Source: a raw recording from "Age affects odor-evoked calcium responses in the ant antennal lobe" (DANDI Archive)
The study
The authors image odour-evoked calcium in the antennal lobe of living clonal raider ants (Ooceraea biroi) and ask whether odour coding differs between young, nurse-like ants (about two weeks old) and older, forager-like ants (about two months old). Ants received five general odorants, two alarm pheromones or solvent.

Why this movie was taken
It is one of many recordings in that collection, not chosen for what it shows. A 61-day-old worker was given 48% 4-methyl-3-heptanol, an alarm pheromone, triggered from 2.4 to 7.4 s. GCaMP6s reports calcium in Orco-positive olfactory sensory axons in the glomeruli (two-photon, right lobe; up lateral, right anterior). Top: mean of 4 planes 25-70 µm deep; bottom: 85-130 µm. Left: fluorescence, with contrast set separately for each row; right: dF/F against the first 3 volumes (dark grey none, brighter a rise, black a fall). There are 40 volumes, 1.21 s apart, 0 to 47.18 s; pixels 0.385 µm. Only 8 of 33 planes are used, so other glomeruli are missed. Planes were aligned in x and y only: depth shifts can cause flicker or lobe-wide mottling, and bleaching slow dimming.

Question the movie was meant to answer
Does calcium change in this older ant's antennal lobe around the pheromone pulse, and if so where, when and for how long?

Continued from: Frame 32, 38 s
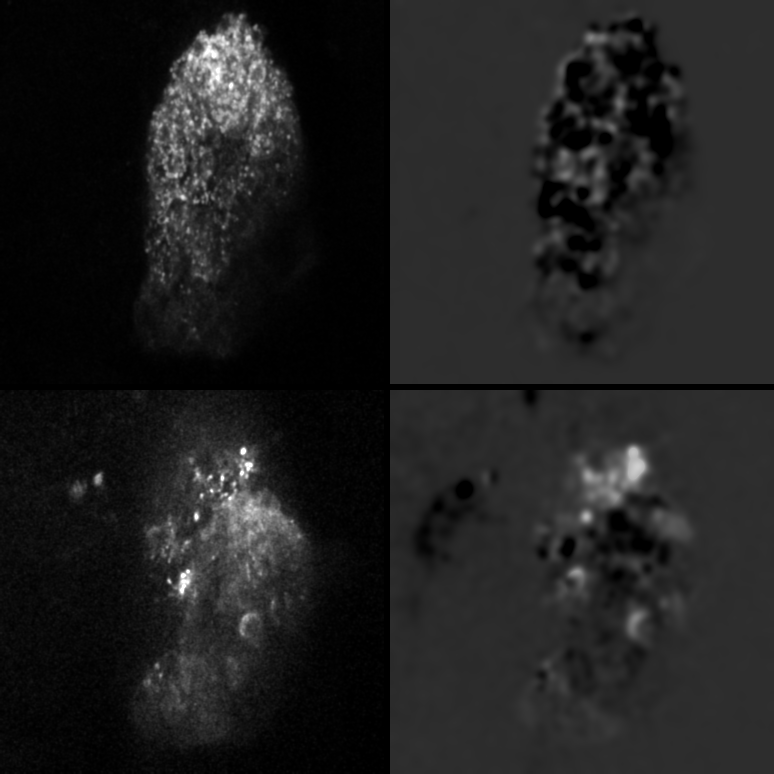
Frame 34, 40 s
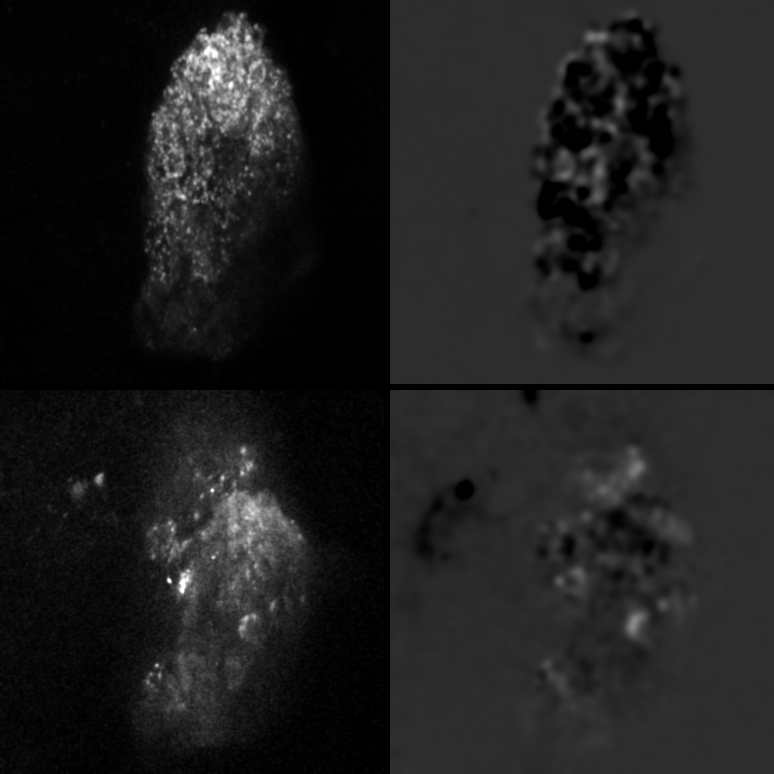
The deep lobe has switched back again: the sensory terminals lateral to the cap held their latest strong rise through 39 s, then lost most of it within one volume. In the same step the posterior-edge cluster merges from separate spots into a more compact core, losses within the cap ease, and the medial arc thickens from a thin rim into a shorter hook. Calcium clearance should dim GCaMP6s terminals without reshaping their neighbours, so this repeat of the 31 s reversal best fits tissue returning to an earlier depth.

The shallow terminals keep nearly the same pattern of gains and losses through the switch. The movement is therefore probably uneven, deforming the deeper lobe more than the surface, rather than carrying the whole brain rigidly.

The arc sits at about half its peak in both positions, about 33 s after the pulse. It has hardly changed since 31 s, so a low level of calcium, or a small lasting offset from the baseline depth, now holds it above its starting level.

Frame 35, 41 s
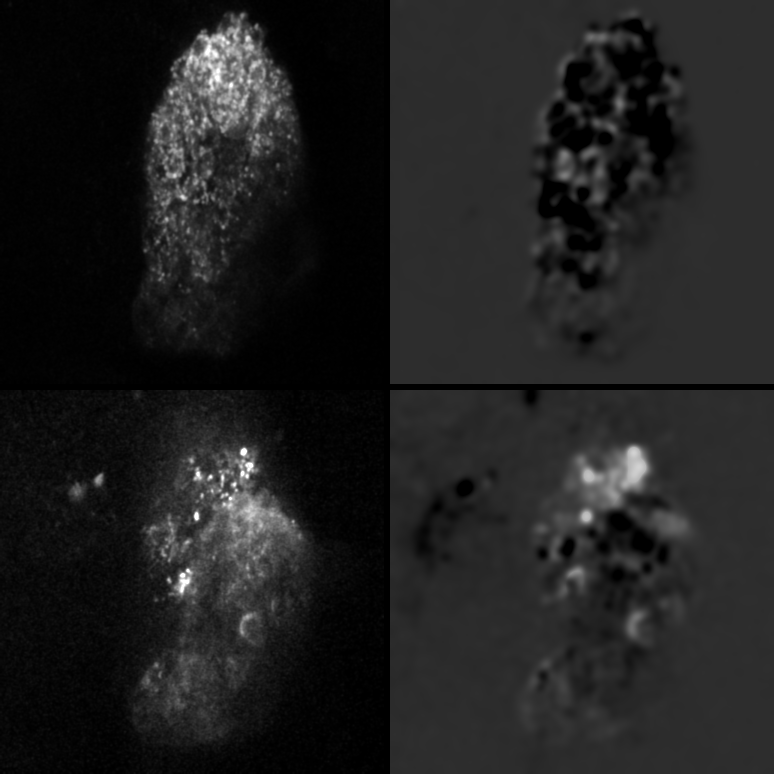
The deep lobe flips again, only one volume after it had settled: many sharp sensory terminals lateral to the cap brighten together, and the lone bright punctum between them and the posterior-edge cluster returns, as it did in the earlier surges. That cluster splits into spots, the cap's losses deepen, and the arc in the medial half goes from a thick hook to a thinner, slightly dimmer crescent. A new burst of firing could brighten the lateral terminals, but it would not reshape the arc and the cluster in the same step. With no new pulse, the brain moving back to its other depth remains the better explanation.

The medial end of the deep lobe also gains a faint, rounded outline, as expected if a different slice of neuropil enters these planes. The shallow meshwork softens slightly but keeps most of its dF/F pattern, again suggesting uneven deformation. The arc is still above baseline. Position now trims its brightness from one volume to the next, but these steps are small beside its slow fall from the 24 s peak.

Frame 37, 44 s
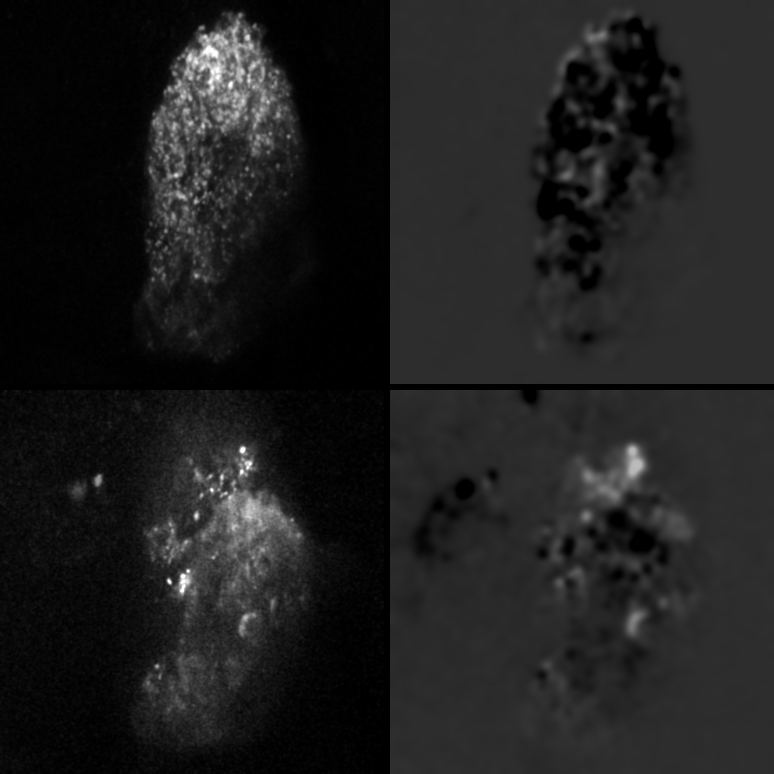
The deep sensory terminals are drifting back from the 41 s position, this time over two volumes rather than in one jump. The terminals lateral to the cap dim in stages, and the lone punctum beside them fades. Taken alone, this gradual fall could pass for calcium clearing from terminals that had fired. However, the rounded outline at the medial end largely disappears by 44 s, while the arc changes from a thin crescent to a shorter, thicker hook without a clear loss of strength. Calcium decay would not produce those changes of shape together, so a slow return in depth fits better.

The return is partial, because the posterior-edge cluster still shows separate spots and the cap's losses remain. The brain therefore probably moves through a range of depths rather than between fixed positions. The shallow puncta sharpen as losses spread slightly, again without a glomerulus-sized rise. The arc, nearly 37 s after the pulse, holds at about half its peak and the patches anterior to it are almost gone, a late tail rather than a sustained response.

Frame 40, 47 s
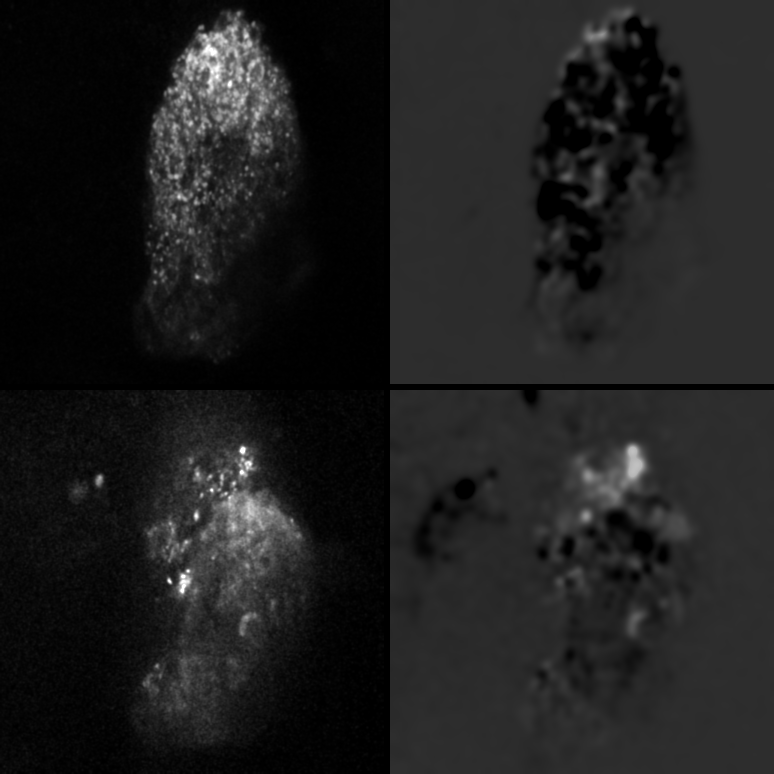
The deep sensory terminals end the recording still shifting. The terminals lateral to the cap stay raised, dip at 46 s and recover by 47 s, when the lone punctum near the posterior-edge cluster brightens again. This resembles the 41 s change on a smaller scale, so a partial return toward that depth explains it better than new firing. The shallow terminals keep their mottling.

The arc loses much of its remaining rise over the last three volumes and ends as a thin, faint crescent, at about a quarter of its peak brightness, roughly 40 s after the pulse. The patches beside it have gone. Its whole course is a gradual rise from about 5 s, a plateau to 24 s and a slow fall, at a time when the lobe is still far from its starting position. A lasting depth offset would not fade like that, and the surges around it followed a different rhythm. One deep glomerulus and its neighbours therefore probably responded to the pheromone. Depth still shapes the arc's outline, and may hasten this last drop, so its exact decay is uncertain. Responses in unsampled glomeruli remain possible.

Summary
Orco-positive sensory axons carry odour signals from the antenna to the glomeruli, where spiking admits calcium and GCaMP6s brightens. Before the 2.4 s trigger, this older worker's terminals showed only weak mottling, but a branched process posterior to the lobe was already fading, probably as tissue drifted in depth. From about 5 s, an arc of terminals in the deep medial half brightened gradually, with a row of patches just anterior to it. The arc was near its highest from about 13 to 24 s, fell to about half by 31 s and ended at about a quarter of its peak. Terminals lateral to the deep cap surged at 8, 28-30, 34, 38-39 and 41 s, often within one volume, while the posterior-edge cluster split into spots. One odour pulse would hardly drive such reversals, so the brain was probably moving through several depths. A small cluster at the shallow medial tip rose from about 7 s, peaked near 16 s and was back near its start by about 30 s. Other shallow terminals showed mottling and growing losses, which movement and bleaching could explain.

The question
Probably yes. The deep medial arc, a single glomerulus-sized shell, and the patches beside it rose from about 2.4 s after the trigger, stayed high for well over 10 s after the pulse, and declined slowly. Three things favour calcium over depth. The arc did not follow the lateral surges. It kept most of its rise at 16-17 s, when the surroundings came nearest to their starting pattern. And in a propionic acid recording from the same ant, at a similar depth, the process faded and the lateral terminals brightened but no such arc appeared. Another older ant given this pheromone shows two deep glomeruli with a similar slow rise and decay, and a third shows a weaker anterior rise. Two limits remain: a second recording of this pheromone from the same ant shows no arc, though it sits at a different depth, and no solvent recording was compared. The shallow medial tip is a weaker candidate, because it changes with depth and also brightens, less strongly, with propionic acid. The diffuse rise on the cap's anterior edge follows the lateral surges, so movement explains it better. Unsampled glomeruli could also have responded.

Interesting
1. The arc looks like a shell, with terminals along one side of a darker core (8, 38 s). Sensory input may be confined to the rim of this glomerulus, as in the honeybee, where stained sensory axons branch mainly in the outer regions of glomeruli (PMC4148592). Moderately sure of the shape. Staining Orco axons, synapses and projection neurons together would test it.

2. The arc's calcium seems to outlast a 5 s pulse by tens of seconds. Odour lingering in the chamber or on the antenna, slow receptor shut-off or weak adaptation could each do this; the movie cannot separate them. Measuring odour concentration at the antenna and recording sensilla during the same pulse would. The depth movement, by contrast, probably does not need this pheromone: it began before the trigger and also occurs with propionic acid.

3. The branched process posterior to the lobe loses its fine branches, while two rounded swellings remain, one dimmer and one still bright (0, 24 s). These could be Orco-positive axons with large varicosities outside the main glomerular mass, or autofluorescent tissue. Identity is uncertain. A high-resolution stack, Orco staining and an ant without GCaMP would distinguish them.

